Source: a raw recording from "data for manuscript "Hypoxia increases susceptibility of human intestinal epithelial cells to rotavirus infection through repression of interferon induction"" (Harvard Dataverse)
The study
The authors compare rotavirus infection of human intestinal epithelial cells in normal and low oxygen, and examine the part played by interferon induction.

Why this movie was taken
It is one of two deposited movies, one field each; the other is the normoxia control. It shows a live monolayer (probably T84, inferred) in hypoxia (oxygen level not recorded), exposed to rotavirus (inferred; strain and dose unknown). Grey is transmitted light with relief contrast; green/cyan is fluorescence inferred to report infection, fluorophore unknown. About 1.36 µm per pixel. 47 frames run from 1 to 24 h on the authors' clock, presumably time after infection; the 30 min step is inferred, so times are good to about 30 min. Frames 2, 8, 14, 20, 26, 32, 38 and 44 (counting from 1) are black because time points are missing, not because of biology. It is a rendered overlay with time label and scale bar cropped off; the brightest green may be saturated, and diffuse haze in the first frames is probably background.

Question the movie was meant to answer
Does the green signal in a rotavirus-exposed monolayer kept in hypoxia change over the first day, and if so when, where and in how many cells?

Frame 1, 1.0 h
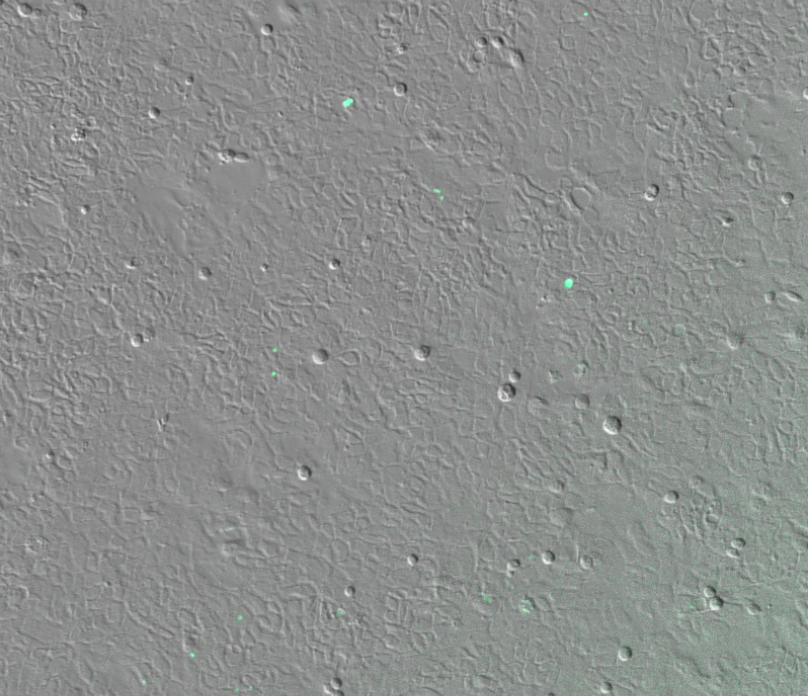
The system is a confluent sheet of human intestinal epithelial cells, probably T84, kept in low oxygen as the gut lining is on its lumenal side. Rotavirus is known from other work to enter such cells, shed its outer capsid and transcribe its double-stranded RNA genome in the cytoplasm, then build viroplasms where new particles assemble. The cells can sense viral RNA through RIG-I and MDA5 and secrete interferons, mainly type III in this tissue, which put neighbours into an antiviral state. Hypoxia reshapes transcription and metabolism through HIF, so it could alter either viral replication or this alarm; the movie tests whether infection, read from the presumed reporter, takes hold over a day.

At about 1 h the epithelium looks intact: tightly packed cells with winding borders cover the field, interrupted by a few smooth patches that may be flatter cells. Scattered round, refractile cells sit on the sheet, probably dying, shed or dividing, and most carry no signal. Only two compact bright bodies and a few faint specks fluoresce. An hour is early for viral protein to accumulate and a fluorophore to mature, so these are more likely autofluorescent dead cells or debris than new infection, and they set the baseline.

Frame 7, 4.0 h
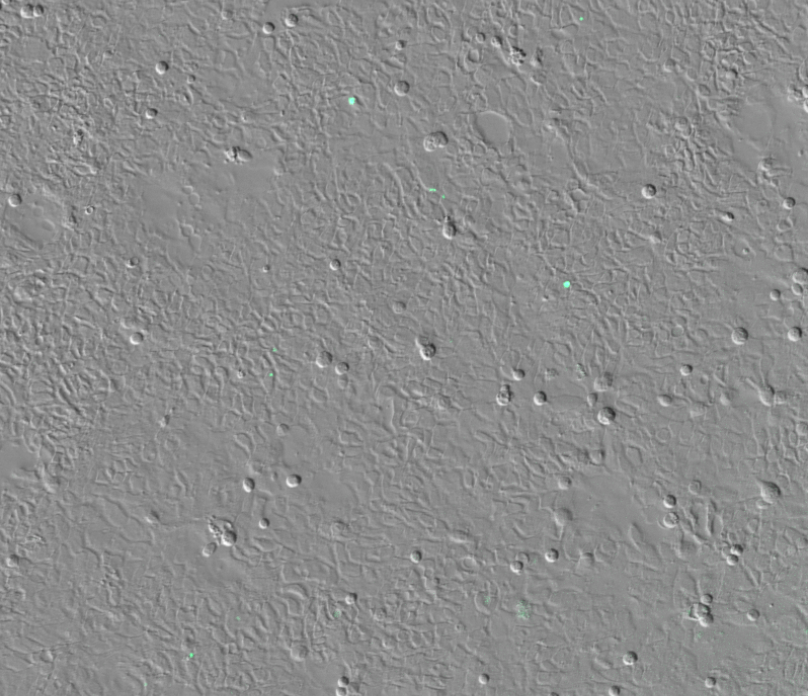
By 4 h no cell has clearly switched on the presumed infection reporter. The two bright bodies stay in place and become slightly more compact, and the few faint specks neither brighten nor spread, which supports autofluorescent debris over new infection. The early diffuse haze fades without marking any cells, as background would. In other work rotavirus is transcribing and building its first viroplasms within these hours, so infection may be running below detection. If the reporter is a GFP-type protein, its chromophore also needs oxygen to mature, so hypoxia could delay the signal.

The epithelium stays confluent but is not static. More rounded, unlabelled cells stand out from the sheet, some in pairs or clusters, probably a mix of mitosis and cell death or shedding. A smooth, sharply rimmed round patch becomes distinct in the upper part of the sheet from about 2.5 h, possibly a small dome lifted by fluid the epithelium transports beneath itself, or a flattened cell. Without reporter signal, neither change can be tied to virus.

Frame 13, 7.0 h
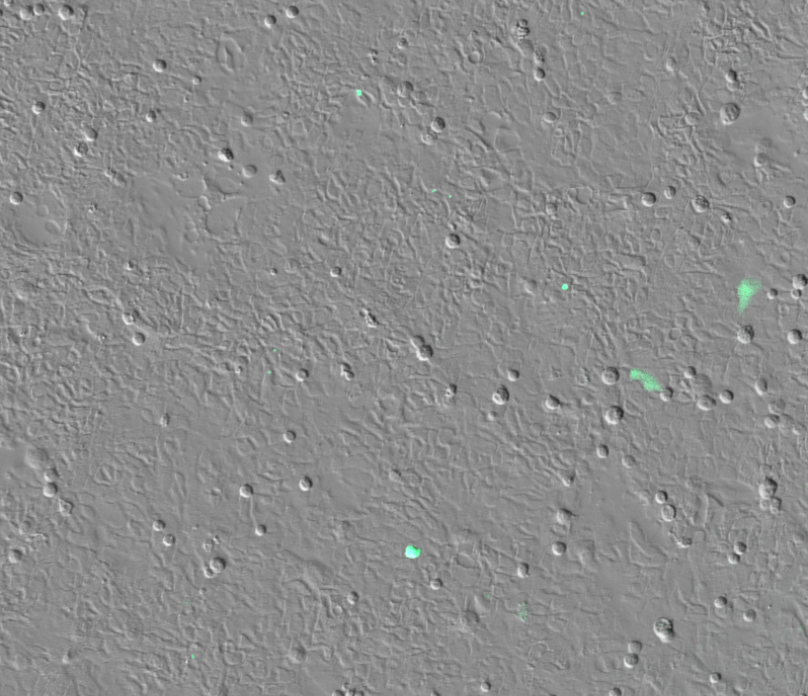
The first cells now switch on the presumed infection reporter. A rounded cell in the lower part of the sheet, unlabelled at 4 h, lights up by 5 h and is intensely bright by 6 h. Because it was already there, this is not debris settling, though dying-cell autofluorescence is possible. Two flat cells to its upper right follow from about 6 h and brighten steadily to 7 h. Their signal fills wedge-shaped and elongated outlines within the sheet, as expected of a protein accumulating in cytoplasm. The companion normoxia field also shows its first cell at 5 h, so low oxygen causes no evident delay in detection. In other work T84 cells were infected with rotavirus carrying UnaG (PMC9472630), whose fluorescence needs bilirubin rather than oxygen (PMC7761731), but the fluorophore here is unknown.

The three cells lie far apart, so they are probably independent primary infections rather than neighbour-to-neighbour spread. Neighbours remain dark, and the original bright bodies do not grow, again fitting debris. The two flat cells keep their place in the sheet, so expression precedes any visible damage there.

The round patch loses its sharp rim around 6 h, which fits a dome collapsing, though not proof. Similar rimmed patches occur in the normoxia field, so they are not a sign of hypoxia. Unlabelled rounded cells persist throughout.

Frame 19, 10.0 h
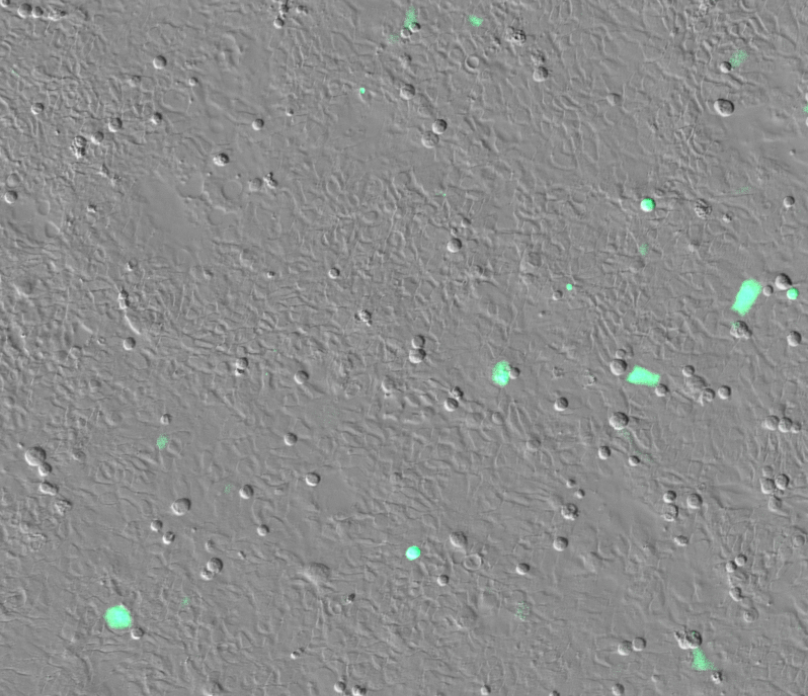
Infection is now emerging asynchronously across the sheet, with reporter-positive cells rising from three to roughly a dozen. Faint signal appears in new cells from about 8 to 8.5 h. A flat cell at lower left goes from barely visible at 8.5 h to intense by 10 h, while others near the upper and lower edges stay dim. Most arise far from the first positives. The first cells needed about 5 h to show signal, so these are probably late primary infections, delayed by differences in dose or entry, rather than second-round spread.

The two early flat cells brighten until signal fills straight-sided outlines, probably reaching their junctions. They remain in the sheet and most neighbours stay dark, though a granular rounded cell touching one gains faint signal by 9.5 h, a possible local spread or overlap.

Two previously dark rounded cells light up abruptly by 10 h. Compact cytoplasm may concentrate the reporter, but fluorescence from dying cells remains possible. Most rounded cells stay negative, so rounding alone does not produce signal.

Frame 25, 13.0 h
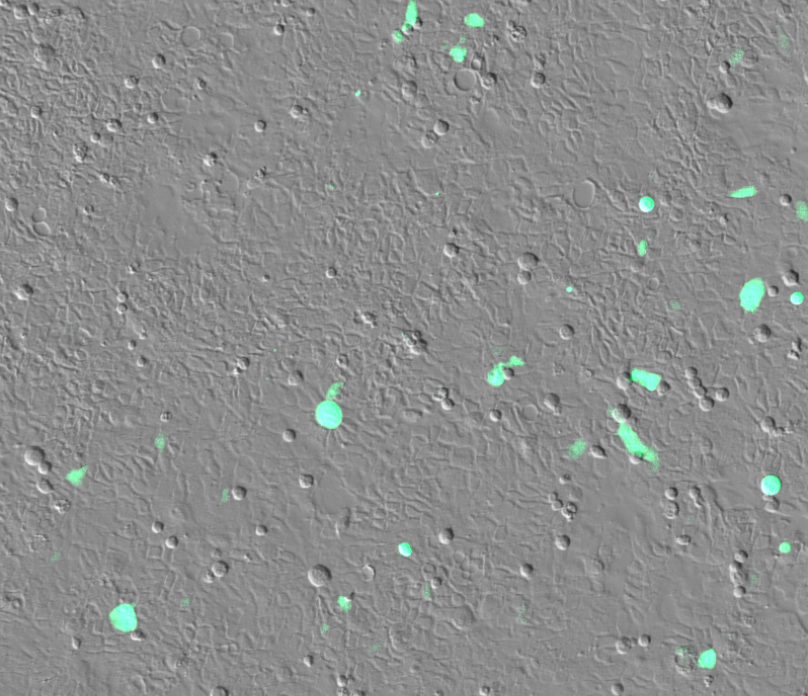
Infection is still recruiting cells, with clearly reporter-positive cells roughly doubling to between two and three dozen. New positives remain scattered, and switch-on is fast once it starts: a large round cell near the centre is a dim disc at 11 h and intense by 12 h, while an elongated cell to its right brightens from 11 h. Different entry times or viral doses probably still explain much of this spacing.

Some positives now sit in pairs. A neighbour of the large round cell glows by 11.5 h, too soon after it for a new viral cycle, so co-infection is likelier. A neighbour of a cell already bright by 10 h also lights up, where local spread is possible. The granular cell suspected earlier shows no clear signal now, weakening that case.

The brightest early flat cells begin losing their straight borders, and one becomes rounder with a ragged edge, probably from failing adhesion or cytoskeleton. Fine lines radiate from the large round cell, as if it pulls on its neighbours. Most of the sheet stays confluent and dark.

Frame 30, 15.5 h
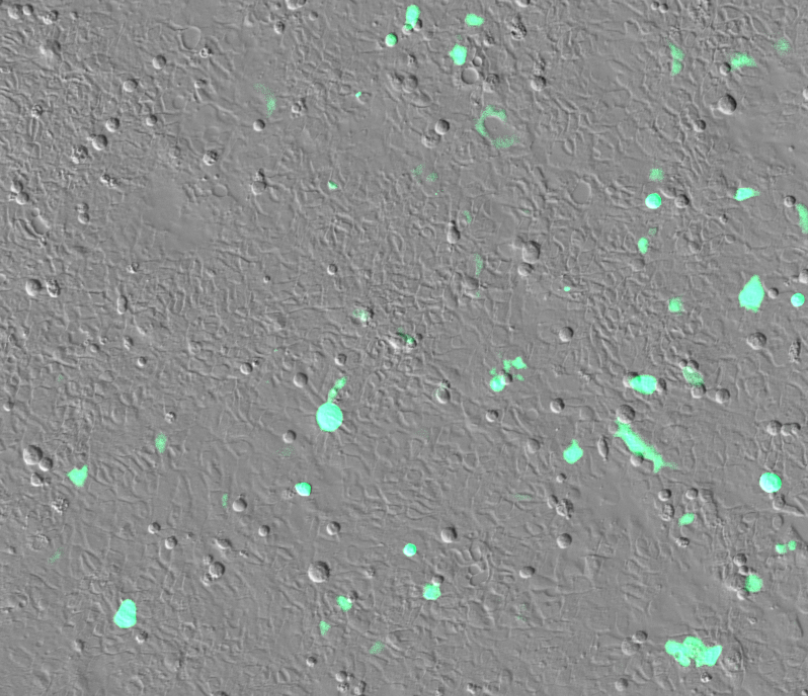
Infection keeps recruiting cells and now forms its first clear multicellular focus, with roughly 40 to 50 reporter-positive cells including dim ones. Near the lower right, faint signal over a granular rounded cell beside an already bright cell at 13 h becomes a patch by 14 h and an intense, ragged cluster by 15 h. Local spread to contacting cells is plausible there, although co-infection or fusion would look similar. In the upper sheet a ring of faint signal builds from about 14.5 h and is clear by 15.5 h. It surrounds a smooth patch at the site of the earlier round patch that lost its rim around 6 h, so it is either one curved cell or several cells bordering that patch switching on together. Other new positives remain scattered, so delayed primary infection probably continues.

Strongly expressing cells are losing their shape. The lower-left early cell narrows, the elongated cell thins to a pointed tail, and a positive patch near the centre separates into a rounded body and small pieces, consistent with retraction or fragmentation. Late viral injury is likely but unproven, since unlabelled cells also round up. Most of the sheet stays dark; whether interferon protects it cannot be read here.

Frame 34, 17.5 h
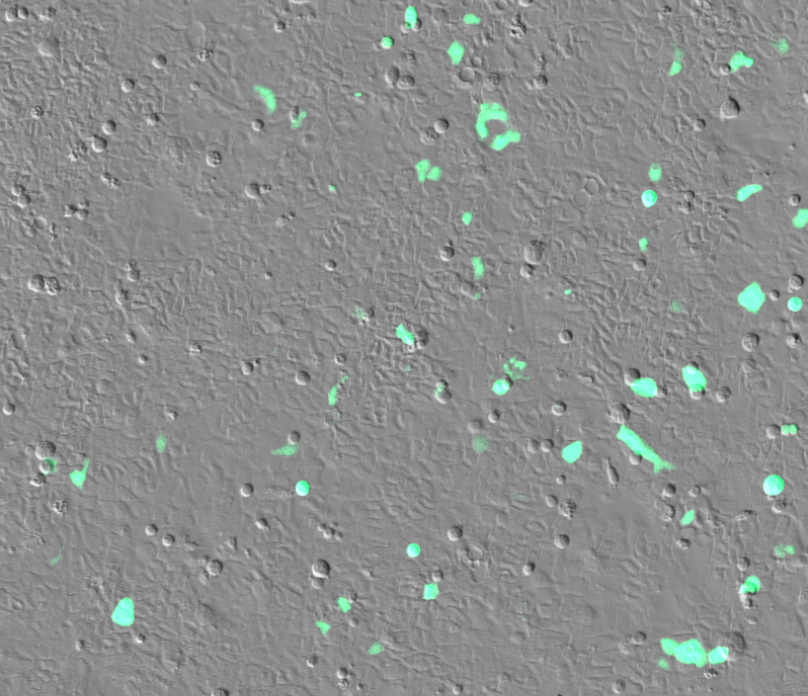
The epithelium is still gaining more infected cells than it loses, and the number of separate positives rises from 40 to 50 at 15.5 h to between 50 and 60. Cells that were faint at 15.5 h now express strongly, including several across the upper centre and one beside the early flat cells on the right. Roughly ten more patches first become clearly detectable. Most lie apart from existing positives, which fits late primary infection, while one at the edge of the lower-right focus could be local spread.

The ring in the upper sheet brightens from 16 h and thickens inward, narrowing its dark centre. It resolves into uneven segments by 17.5 h, favouring several neighbouring cells over one curved cell.

The large round cell near the centre elongates at 16 h and is gone by 17 h, about 6 h after its signal became clear. A small granular remnant stays where the surrounding cell borders converge, and its positive neighbour remains. Sudden lysis or extrusion is likely, and no open gap remains. In other work, rotavirus-infected MA104 cells died about 4 to 6 h after their reporter became detectable (PMC11854656). Another positive cell on the right fades by 17.5 h to about a fifth of its 14.5 h signal; leakage, degradation or movement out of focus could explain this. The patch near the centre fragments further, strengthening the case for late injury, though viral causation is unproven.

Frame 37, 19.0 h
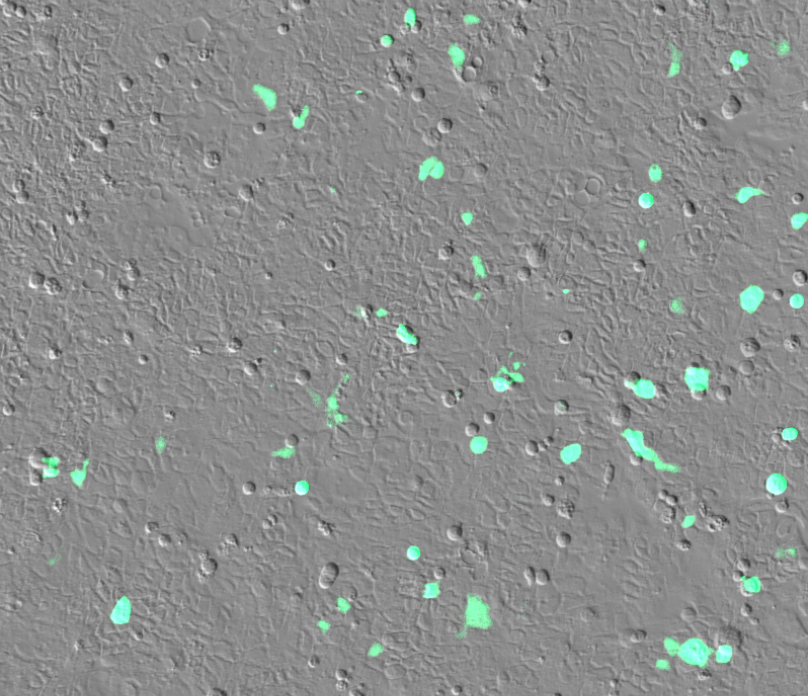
Infection returns to the place where an infected cell was just lost. New signal appears by 18 h at the edge of the remnant left by the large round cell, and by 19 h it joins the surviving positive neighbour and a faint new arm in a branching patch. Virus released by the lost cell could have infected its neighbours: in MA104 cells, neighbours of a dead infected cell became positive 2 to 4 h after its death (PMC11854656). Residue from the lost cell or staggered co-infection could still contribute.

Recruitment and loss now roughly balance, so the total stays between 50 and 60. The biggest loss is the ring in the upper sheet, whose segments all vanish between 17.5 and 18 h. Such a joint loss weakens my earlier reading of separate neighbours and favours one connected unit (a single curved cell, a fused group or a raft) that detached or lysed. The sheet there shows no obvious hole, so the unit may have lain on top, or neighbours closed in quickly.

Elsewhere, a large flat cell near the lower edge is barely visible at 18 h and strong by 19 h, while a faint disc below the centre becomes intense over the same interval. The flat cell has no positive neighbour touching it, so it could be a delayed primary infection or one seeded by released virus. The main cell of the lower-right focus rounds up, consistent with late injury. Most of the sheet stays dark.

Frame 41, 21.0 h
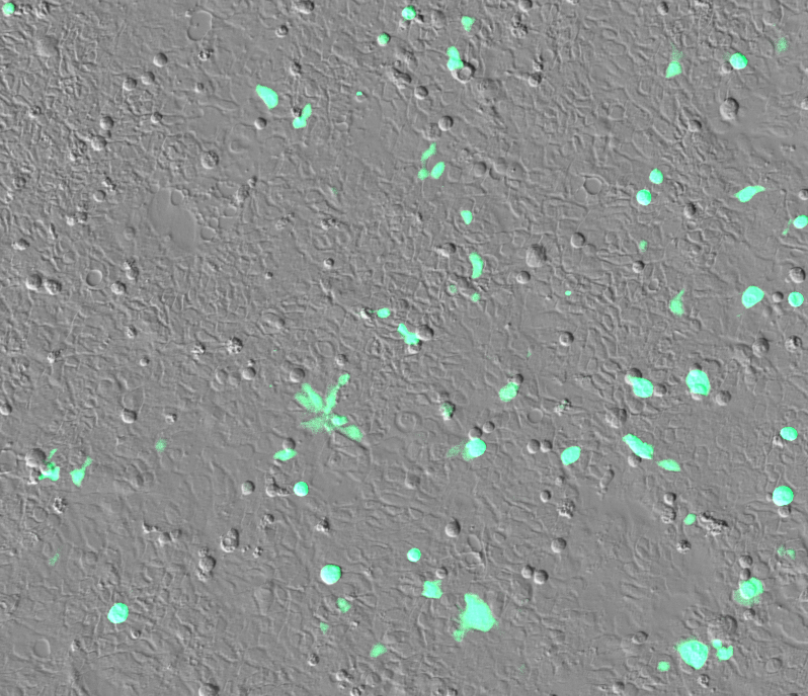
Infection now appears to grow partly by local foci. Around the remnant of the lost large round cell, the branching patch becomes by 20 to 20.5 h a rosette of petal-shaped arms converging on that spot, and it is still brightening at 21 h. Signal rising within several cell-like outlines is hard to explain by residue alone. It favours neighbours that closed in around a dying or extruded cell and then switched on 1 to 4 h after its loss, consistent with infection by released virus, though staggered co-infection or one branched or fused unit remains possible. Faint signal also appears beside two strong positives, below centre and at lower right, by 21 h, where spread and leakage remain open.

A rounded, unlabelled cell in the lower sheet shows faint granules at 20 h and is intense by 21 h, so rounding preceded detectable reporter there. The cell on the right that had faded by 17.5 h is back to its earlier peak by 21 h, so it had not been lost.

Late injury continues: the lower-left early cell rounds up, the elongated right-hand cell separates from its tail, and the fragmented central cell loses its surrounding pieces. Separate positives edge up to about 60 and cover roughly a tenth more area than at 19 h, with most of the sheet still dark.

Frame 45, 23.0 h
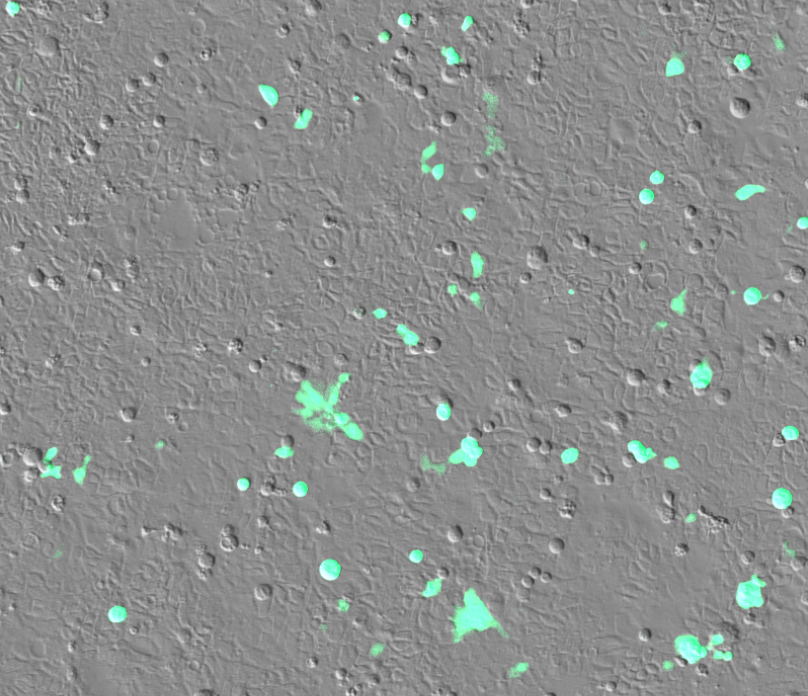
Infection now looks more like spread within local foci, while infected cells elsewhere are being lost. Below centre, the faint signal beside a bright cell sharpens by 21.5 to 22 h into a strong, cell-like outline, and a further faint patch lies beyond it by 23 h. This stepwise outward sequence weakens leakage there and favours cell-to-cell spread, though staggered co-infection is possible; the first bright cell is still in place, so its death was not required. The rosette keeps brightening and fills in between its arms. At lower right, the faint signal beside a bright cell merges with it into one larger, ragged positive unit.

New signal also returns to the site of the ring lost by 18 h: a trace at 22 h becomes two faint, grainy patches by 23 h. This is a second lost site to become positive again, here after about 4 to 5 h. Isolated cells still switch on, such as one near the lower edge from 21.5 h, and two rounded cells progress from faint or undetectable signal to intense over 1 to 2 h.

Three bright cells vanish within single intervals, one by 21.5 h and two by 22 h, probably through lysis or detachment. One of them is an early flat cell that had been positive since about 6 h, and it leaves only faint residue. The other early flat cell shrinks into a ball. The total stays near 60, and most of the sheet remains negative.

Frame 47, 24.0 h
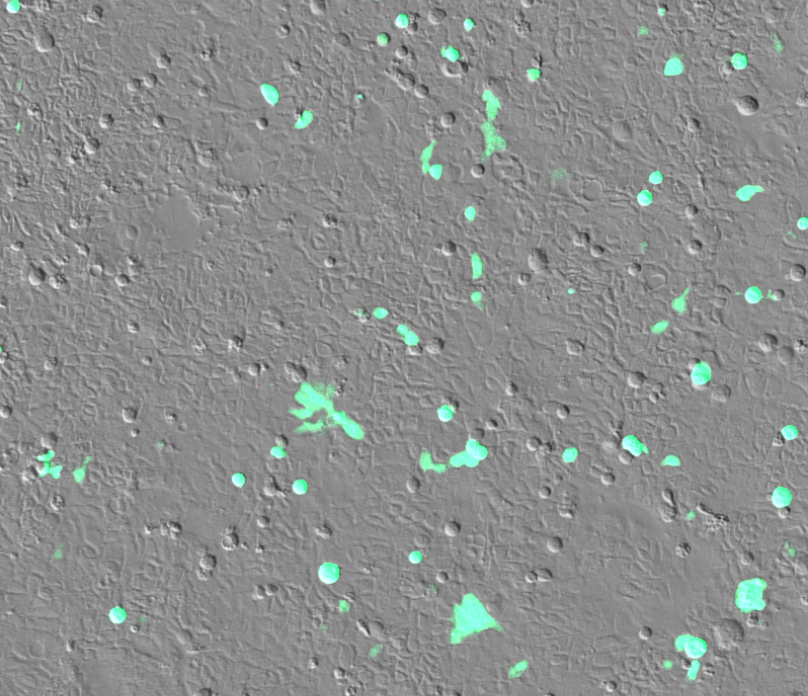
Infected cells are still being both recruited and lost at 24 h, so hypoxia has not stopped reporter expression within the first day. Below centre, the faint outer patch sharpens by 23.5 h and is strong by 24 h, extending the stepwise sequence and favouring local spread, though a dark gap keeps staggered infection possible. The two grainy patches at the former ring site fill in over the same hour, a rounded cell near the upper edge goes from faint to intense in 30 min, and another faint grainy patch appears at 24 h.

Losses are equally abrupt. The rosette loses its upper arm by 23.5 h while the others persist, favouring several separable cells over one unit. That arm was the neighbour of the lost large round cell, positive since about 11 h, so the oldest infected member went first. A small central cell vanishes by 23.5 h, and a bright cell near the lower triangular one leaves only faint residue by 24 h, probably through lysis or detachment.

Positives remain near 50 to 60 in a mostly dark, confluent sheet; interferon protection or uneven susceptibility could explain that restriction, but neither is measured here.

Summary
A confluent human intestinal epithelium, probably T84, was kept in hypoxia with rotavirus, and the presumed reporter reads viral protein accumulating in single cells. Through 4 h only a few debris-like bodies fluoresced. A rounded cell switched on by 5 h and two distant flat cells from about 6 h. Scattered cells followed asynchronously, probably mostly primary infections differing in dose or entry time: about a dozen by 10 h, two to three dozen by 13 h, 40 to 50 by 15.5 h and 50 to 60 by 17.5 h.

Recruitment and loss then roughly balanced in number, though the area covered by signal grew by about another fifth to 24 h. Many strong expressers retracted, rounded or vanished, consistent with late viral injury, although unlabelled cells also rounded. From about 18 h local foci became prominent: the rosette grew around the remnant of a lost infected cell, and a cluster below centre extended stepwise. Local spread is therefore likely but not proven. The sheet remained largely confluent and reporter-negative. Interferon could contribute to that restriction but was not measured.

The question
Yes, the signal changes. It is essentially at baseline at 1 to 4 h, appears at 5 to 6 h, and the number of positives rises most from 8.5 to 17 h. The number then nearly levels at 50 to 60, while individual cells continue to gain and lose signal. Compare 1, 10, 15.5, 17.5, 21 and 24 h. Positives are scattered singly at first, more numerous in the centre and right than at left, with small foci later.

The companion normoxia field also shows its first cell at 5 h but levels near a dozen patches after about 10 h, against about 60 patches in hypoxia at 24 h, roughly a fivefold difference. The gap opens mainly after 10 h, through continued recruitment in hypoxia rather than earlier onset. This is one field per condition, with unknown dose matching and possibly different display scaling, and the hypoxic sheet already has more isolated rounded cells at the start. The movies therefore show an association, not a cause. Reporter identity is inferred, and spread cannot be separated from staggered co-infection.

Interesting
1. Infection reappears where infected cells were lost. The rosette grows around the remnant of the large round cell gone by 17 h, with first signal at 18 h and arms by 19 to 20 h; two patches occupy the site of the ring lost by 18 h from 22 to 23 h. Neighbours may close around dying or extruded cells and catch released virus, as in MA104 cells, where neighbours turned positive 2 to 4 h after the first cell died (PMC11854656). Three bright cells lost at 21.5 to 22 h had no such return within about 2 h. Confidence: high for position, moderate for local infection, low for extrusion. Test: confocal imaging with membrane and actin markers, plus neutralising antibody after entry.

2. Positive cells have different fates. Some rounded cells stay bright from 10 to 24 h, whereas others vanish within 30 min. One cell fades to a fifth of its signal by 17.5 h and recovers by 21 h, so dimming alone does not mark death. Different death pathways or weak attachment could explain the abrupt losses. Confidence: high for the difference, low for cause. Test: live caspase and membrane-integrity dyes with inhibitors.

3. Recruitment continues past 10 h in hypoxia but not in the normoxia field. Weaker interferon protection in low oxygen is one explanation: in other work T84 cells lacking the type III interferon receptor supported more rotavirus spread (PMC9472630). A more fragile epithelium or a different effective dose are others. Confidence: moderate for the difference, low for cause. Test: replicate fields, an interferon-response reporter, JAK inhibition and staining for viral antigen, in both oxygen conditions.

